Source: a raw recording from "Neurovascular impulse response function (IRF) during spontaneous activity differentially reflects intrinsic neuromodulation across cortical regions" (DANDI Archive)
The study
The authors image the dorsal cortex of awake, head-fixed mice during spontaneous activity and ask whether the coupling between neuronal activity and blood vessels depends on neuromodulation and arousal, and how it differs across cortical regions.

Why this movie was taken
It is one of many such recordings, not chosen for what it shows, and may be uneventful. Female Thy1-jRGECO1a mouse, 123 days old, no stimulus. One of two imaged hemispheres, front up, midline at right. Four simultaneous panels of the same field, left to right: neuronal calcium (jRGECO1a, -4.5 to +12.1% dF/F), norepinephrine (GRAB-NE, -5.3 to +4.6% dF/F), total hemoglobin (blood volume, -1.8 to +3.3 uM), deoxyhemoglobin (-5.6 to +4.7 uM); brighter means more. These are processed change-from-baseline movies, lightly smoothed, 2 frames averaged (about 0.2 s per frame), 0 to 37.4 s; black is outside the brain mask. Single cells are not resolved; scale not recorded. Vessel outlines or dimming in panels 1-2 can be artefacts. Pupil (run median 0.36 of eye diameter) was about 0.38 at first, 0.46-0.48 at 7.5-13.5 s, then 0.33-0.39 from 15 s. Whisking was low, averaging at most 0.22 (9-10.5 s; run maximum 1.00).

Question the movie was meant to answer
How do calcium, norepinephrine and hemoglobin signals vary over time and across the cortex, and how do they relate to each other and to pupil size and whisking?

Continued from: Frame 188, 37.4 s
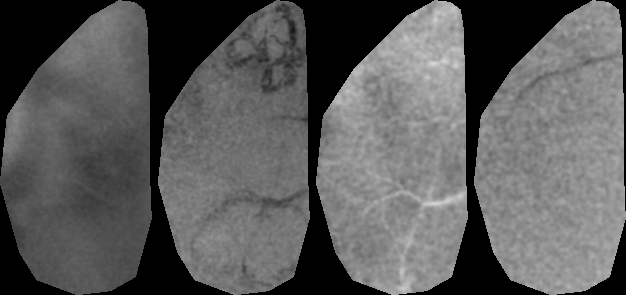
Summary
Excitatory neurons, noradrenergic input and vessels interact here at different speeds. Calcium changed in regional bursts lasting from a few tenths of a second to about 3 s. Blood volume mostly rose and fell across the whole hemisphere, and deoxyhemoglobin moved oppositely about half a second to a second later as inflow outran or lagged oxygen use.

The cortex began poorly oxygenated (0.0 s), then reoxygenated by 3.4 s. From 5.8 to 8.8 s, as the pupil dilated, calcium rose across the hemisphere: above 10% medially, about 4% elsewhere. Only the medial area filled; its branching vessels, probably dilated arterioles (7.2 s), outlasted the firing. Blood volume collapsed by 13.6 s.

With the pupil small, the hemisphere filled and emptied repeatedly, with blood-rich states near 19.0, 22.4, 27.6, 31.4, 34.0 and 37.0 s. Regional bursts alternated with broad silences, as at 20.2, 24.4 and 33.2 s. The rear transverse vein cleared slightly after the tissue, supporting its identity as a vein.

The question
The movie answers this partly. Blood volume has a shared and a local part. Hemisphere-average calcium hardly predicts hemisphere-average volume after 15 s, and vessels refill while most neurons are quiet (17.4, 37.0 s). But once the hemisphere averages are removed, each region's volume follows its own calcium by about 1 s, most strongly medially and frontally, weakly at the back. Silence counts too: anterolateral volume was lowest 0.8 s after neurons there stopped at 20.2 s. Local and global components have been separated before in mouse visual cortex, where the global part followed the pupil (PMC4922613).

GRAB-NE is mostly a mirror of blood volume after 17 s, with no delay, as absorption predicts; such occlusion can match real GRAB signals in size (PMC12119086). Allowing for this, one release remains: it starts near 6 s, peaks at about 2-3% near 9 s, largest medially, and fades by about 17 s as the pupil shrinks. During it, active cortex outside the medial area gained little blood, which fits constriction but does not prove it. Whisking was too low to test, and one arousal episode cannot establish that coupling depends on arousal.

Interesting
1. Broad filling recurs irregularly, every 2-5 s or so, often without preceding calcium. This could be vasomotion or systemic pressure changes, or reflect neurons that jRGECO1a misses. I am confident of the recurrence but not the cause. Recording blood pressure, breathing and both hemispheres, or silencing cortex, would separate these.

2. Anterolateral neurons reached about 6% at 1-2 s and again at 8.6 s, yet their territory filled strongly only the first time. Norepinephrine constriction, competition from the medial area or a different phase of the shared rhythm could explain this. I am confident of the difference, not the cause. Many averaged events, with adrenergic receptors blocked, would test it.

3. Frontal loops darken in GRAB-NE during filling (27.6, 37.4 s) without equally clear loops in total hemoglobin, and they track frontal blood volume closely. Meningeal vessels that the absorption correction misses could explain this; true norepinephrine compartments seem unlikely. I am fairly confident they are optical. A norepinephrine-insensitive sensor and depth-resolved imaging would decide.

